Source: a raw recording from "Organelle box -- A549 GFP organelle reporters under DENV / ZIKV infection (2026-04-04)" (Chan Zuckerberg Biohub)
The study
Live human lung adenocarcinoma A549 cells, each well carrying one GFP-tagged organelle marker, were imaged every 6 h on a spinning-disk confocal, uninfected or after addition of Dengue or Zika virus.

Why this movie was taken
It is one of 18 Dengue fields (wells B2 and B5) filmed with this marker, alongside 18 Zika and 18 uninfected fields; the collection allows organelles to be compared across conditions. Nobody chose this field for what it shows, and it may be uneventful. This one is from well B2. Left panel: GFP-tagged GOLGA2, a Golgi apparatus marker, as a maximum projection that may not span the full cell depth, gamma 0.7, with fixed contrast; the brightest parts can saturate. Right panel: the same field in label-free phase, one plane, reconstructed from brightfield. Scale 0.352 µm per pixel. Five frames, at 0, 6, 12, 18 and 24 h after the first; virus was added a few hours before filming, exact time and dose not given. No channel reports which cells are infected. Cells can move, divide or detach unseen between frames. Bleaching, drift and focus are uncorrected.

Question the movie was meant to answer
Do the amount, shape or position of the Golgi marker, and the cells' number and appearance in phase, change over 24 h in a Dengue-exposed well, and if so, when and in which cells?

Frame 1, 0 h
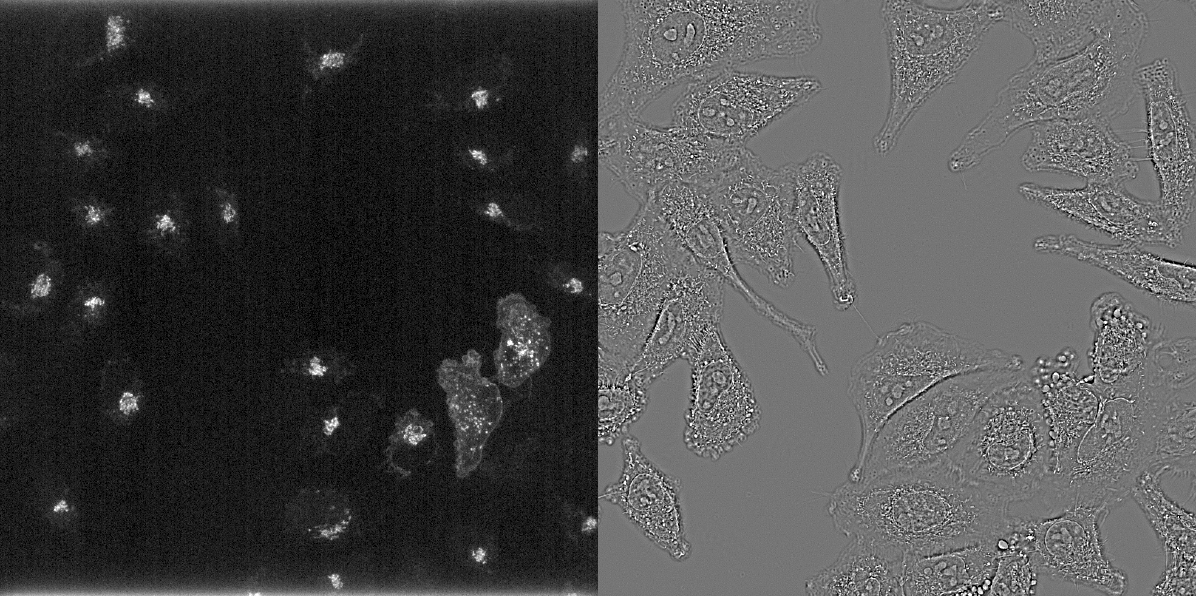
These A549 lung carcinoma cells carry GFP on GOLGA2 (GM130), a matrix protein on the cis face of the Golgi. In other work it helps tether vesicles arriving from the ER and supports linking of stacks into a ribbon, which microtubules and dynein gather near the centrosome. Dengue depends on this route: its RNA replicates on ER-derived membranes, virions bud into the ER, then pass through the Golgi, where their glycans are processed and furin cleaves prM. The experiment asks whether exposure disturbs the organelle over the next day.

For now, most cells keep an intact Golgi, a single compact cluster beside the nucleus, and in phase they are spread or elongated, with clear nuclei and nucleoli. One broad cell in the lower group instead carries its Golgi as a looser arc along the nuclear edge, which may be ordinary variation.

Two neighbouring cells differ sharply: GOLGA2 puncta are scattered through a raised diffuse signal, and their phase counterparts are granular, with vesicles or blebs at the margin. They are probably stressed or dying, with the Golgi fragmented, though autofluorescence could contribute. Only hours after virus addition, Dengue-induced death would be early, and nothing marks infection, so pre-existing damage is at least as likely.

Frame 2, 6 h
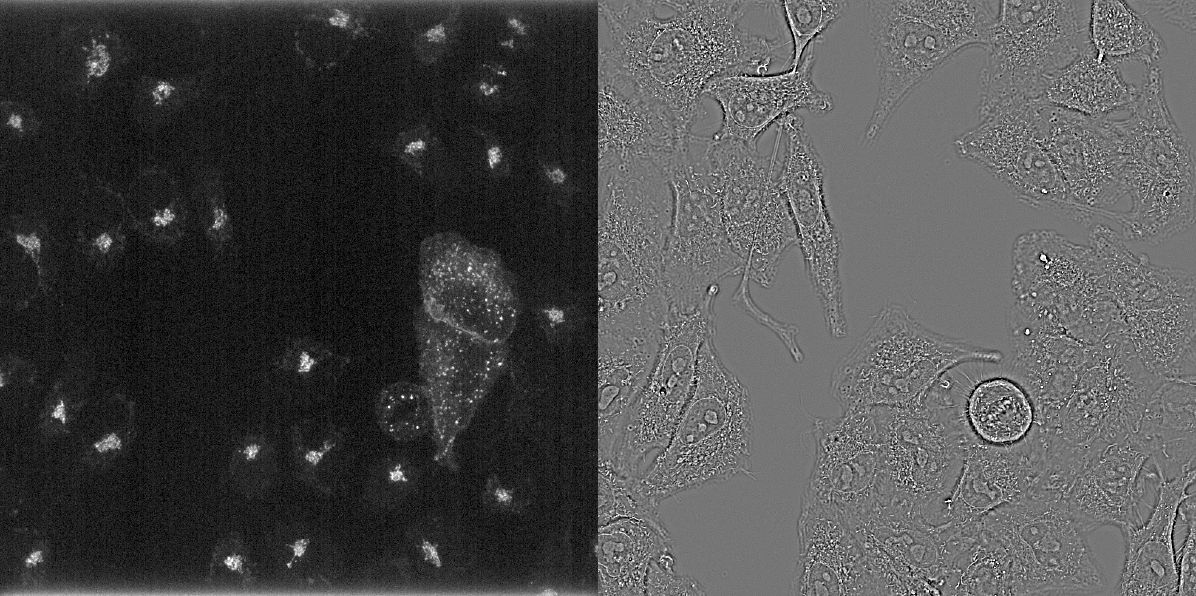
The two GOLGA2-punctate cells have survived and respread: in phase, their granular, blebbed outlines have given way to broad, flat bodies. This weakens my earlier reading that they were dying. They still lack a compact Golgi, and many puncta lie in a diffuse signal reaching their edges. Persistent Golgi dispersal is possible, but so is mislocalised or overexpressed GOLGA2, or a cell with a different tag; infection is not needed to explain it.

Beside them, a cell has rounded up smoothly and its GOLGA2 has broken into a few bright puncta around a dark centre, where phase shows a central, chromosome-like band. It is probably in mitosis: in other cells, CDK1 phosphorylates GM130, weakening vesicle tethering as the Golgi disassembles. Two small cells joined by a thin bridge near the top are probably recent daughters, with loosely grouped Golgi pieces that may be reassembling.

Most other cells keep a compact juxtanuclear Golgi, so no field-wide Dengue effect is visible.

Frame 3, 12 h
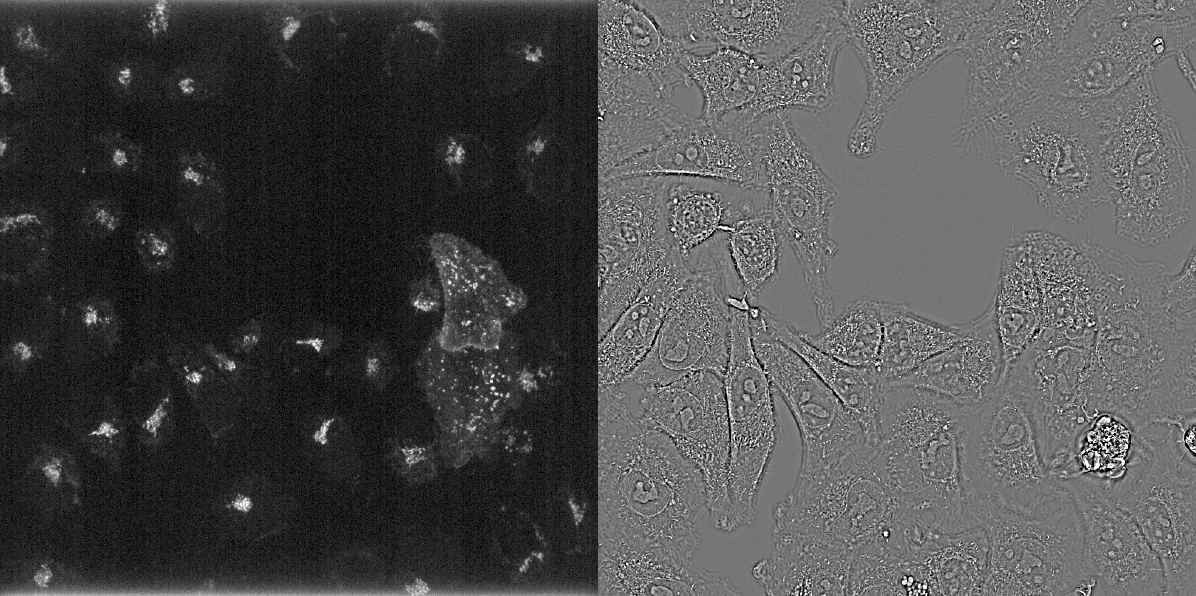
Over these six hours the population kept dividing and rearranging, while most cells held a compact GOLGA2 cluster by the nucleus. In the left group, two small cells are joined by a thin bridge, probably new daughters. Their Golgi is a loose cluster, with outlying fragments in one, as expected while stacks are regathering after mitosis. Nearby cells have moved into open space and elongated, and several carry drawn-out Golgi, which may simply follow cell shape and polarity.

The rounded, probably mitotic cell is no longer where it was; whether it divided cannot be traced. A granular, blebbed cell now sits a short distance away, probably dying, with only weak GOLGA2 fragments there. Infection, failed mitosis or unrelated death could explain it.

The two punctate cells persist, still spread and without a compact Golgi, so their pattern is stable rather than a prelude to rapid death. Dengue could disturb the Golgi later, but no general dispersal is visible yet.

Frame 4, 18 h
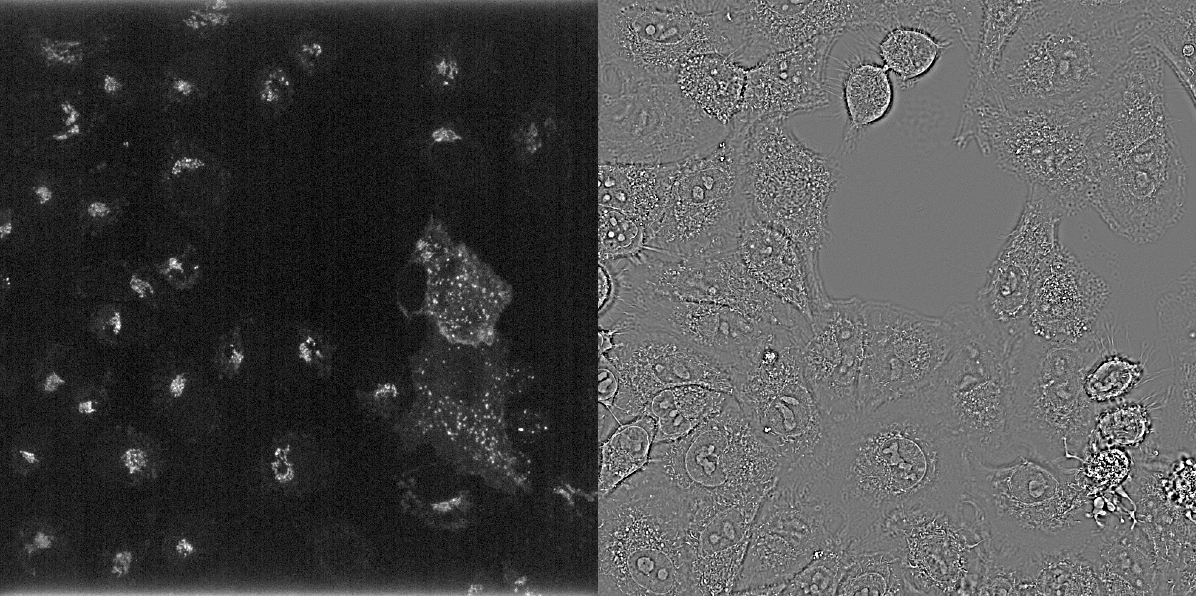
The Golgi has loosened in many cells over these six hours, although it stays beside the nucleus. About half of the clusters, 14 of 27 apart from the two punctate cells, are now open loops, arcs or separate pieces, against roughly one in ten in three uninfected fields at the same time. Division explains only some: beside the remaining gap, two rounded cells touch, probably daughters late in or just after division, each with a loose group of GOLGA2 pieces. Flat interphase cells show it too, including a large one whose Golgi has opened into a loop. The ribbon is probably unlinking. In other cell types, Dengue infection or its NS1 protein alone spreads GM130 through the cytoplasm (PMC8648732), so a milder viral effect is plausible, though nothing marks infection here.

The sheet is still closing up. The elongated cells of the lower left group have given way to broader, flatter ones with mostly compact Golgi, so flattening alone does not open the organelle.

The granular cell at lower right has broken into blebs and strands, supporting death. Two small rounded neighbours with sparse GOLGA2 puncta could be new daughters or stressed cells. The two punctate cells remain spread and without a compact Golgi; their pattern began much earlier and looks separate.

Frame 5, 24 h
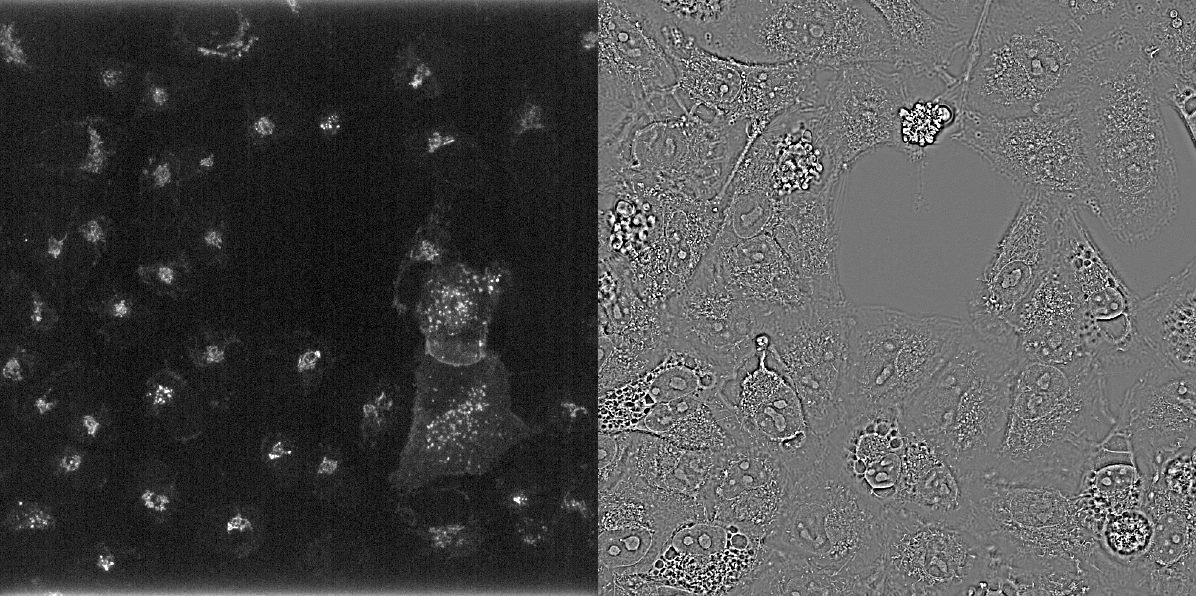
Cell condition worsens over this interval while the sheet keeps closing the gap. Phase shows several cells newly packed with large vacuoles, mainly in the lower groups and beside the upper punctate cell, and others have become granular, blebbed masses, including one at the gap edge where the presumed daughters sat; whether it is one of them cannot be traced. No cell is packed with vacuoles like this in three uninfected fields at 24 h, while two other Dengue fields have them, which points to exposure rather than crowding or age of the culture.

Most cells still hold their Golgi beside the nucleus, but about half of the clusters (18 of 34) stay open or in pieces, against about one in seven in the uninfected fields. The loosening therefore persists and reaches cells that look healthy in phase. Damaged cells go further: a contracted, tailed cell has GOLGA2 broken into bright, coarse puncta, and some vacuolated cells carry clumped, brighter pieces. Zika virus swells the ER into vacuoles in other work (PMC6971992), and a similar Dengue effect would fit, but endolysosomal swelling could look alike and no signal shows which cells are infected.

The two punctate cells survive without a compact Golgi, although their puncta now lie more centrally. Their early, lasting pattern looks separate from this later damage.

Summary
GOLGA2 (GM130) marks the cis-Golgi, where cargo from the ER arrives. In other cells, microtubules and dynein gather its stacks beside the nucleus, mitosis disperses them, and daughters rebuild them. Dengue virions bud into the ER and mature through this route.

At 0 h, most A549 cells had a compact juxtanuclear Golgi, while two granular or blebbed neighbours had scattered puncta over a diffuse signal. By 6 h those two had spread flat, and a probable mitotic cell beside them had rounded up, its GOLGA2 in a few puncta. Rounded or bridged pairs, probably daughters, at 6, 12 and 18 h held loosely grouped Golgi pieces. The sheet spread and filled much of its open space, with isolated dying-looking cells at 12 and 18 h. By 18 h the Golgi had opened into loops, arcs or pieces in about half the cells, still beside the nucleus, and it stayed so at 24 h. By then several cells had filled with vacuoles and others had become blebbed masses, some with coarse, bright GOLGA2 clumps. The two punctate cells persisted throughout.

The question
Yes for Golgi shape and cell appearance; the cause is only partly answered. Leaving out the two punctate cells, open or broken Golgi made up 1 of 19 at 0 h, 3 of 19 at 6 h, 7 of 23 at 12 h, 14 of 27 at 18 h and 18 of 34 at 24 h. Some of the 12 h cases are drawn-out or dividing cells, so the clear onset lies between 12 and 18 h. Three uninfected fields stayed near one in ten at 18 h and one in seven at 24 h, while two other Dengue fields, one per well, rose to more than half. Position changed little. Signal per Golgi fell, but it also fell in two of the three uninfected fields, so a loss of marker is not established. Golgi counts rose and open space shrank from about 29% to 7% of the field, so the population grew, as it did uninfected. Vacuolated cells and more blebbed masses appeared between 18 and 24 h, in the left, lower and right groups and at the gap edge. The uninfected fields show isolated dying cells but none packed with vacuoles. Dengue exposure is therefore the likely cause of the loosening and vacuoles, but few wells were compared and no marker shows which cells are infected.

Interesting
1. The Golgi loosens before vacuoles appear, and in cells that look healthy. In BHK-21 and Vero cells, Dengue or its NS1 alone disperses GM130 as a Golgi stress response (PMC8648732); here the pieces stay gathered by the nucleus, perhaps an earlier or milder stage. I am confident of the loosening, moderately of the link to exposure. NS1 staining in these wells would show whether open Golgi belong to infected cells or also to uninfected neighbours.

2. Vacuoles crowd the cytoplasm at 24 h while several of these cells keep a clear nucleus and clustered Golgi. This could be ER-derived swelling that spares Golgi position, as Zika virus causes in other work (PMC6971992), or endolysosomal swelling. Confidence in the vacuoles is high, in their origin low. ER and LAMP1 markers with NS3 or dsRNA staining, filmed every few minutes, would separate these.

3. The two punctate cells carry diffuse signal to their edges, with a bright line where they meet from 6 h onward. Their fusion protein may reach the plasma membrane, be overexpressed (excess GM130 forms droplets in other cells, PMC7160038), or be a different tag from a contaminating cell, though overlapping edges could also brighten the line. I am fairly confident they are atypical, not of the cause. Staining for endogenous GM130 and a trans-Golgi protein, plus genotyping sorted cells, would test it.

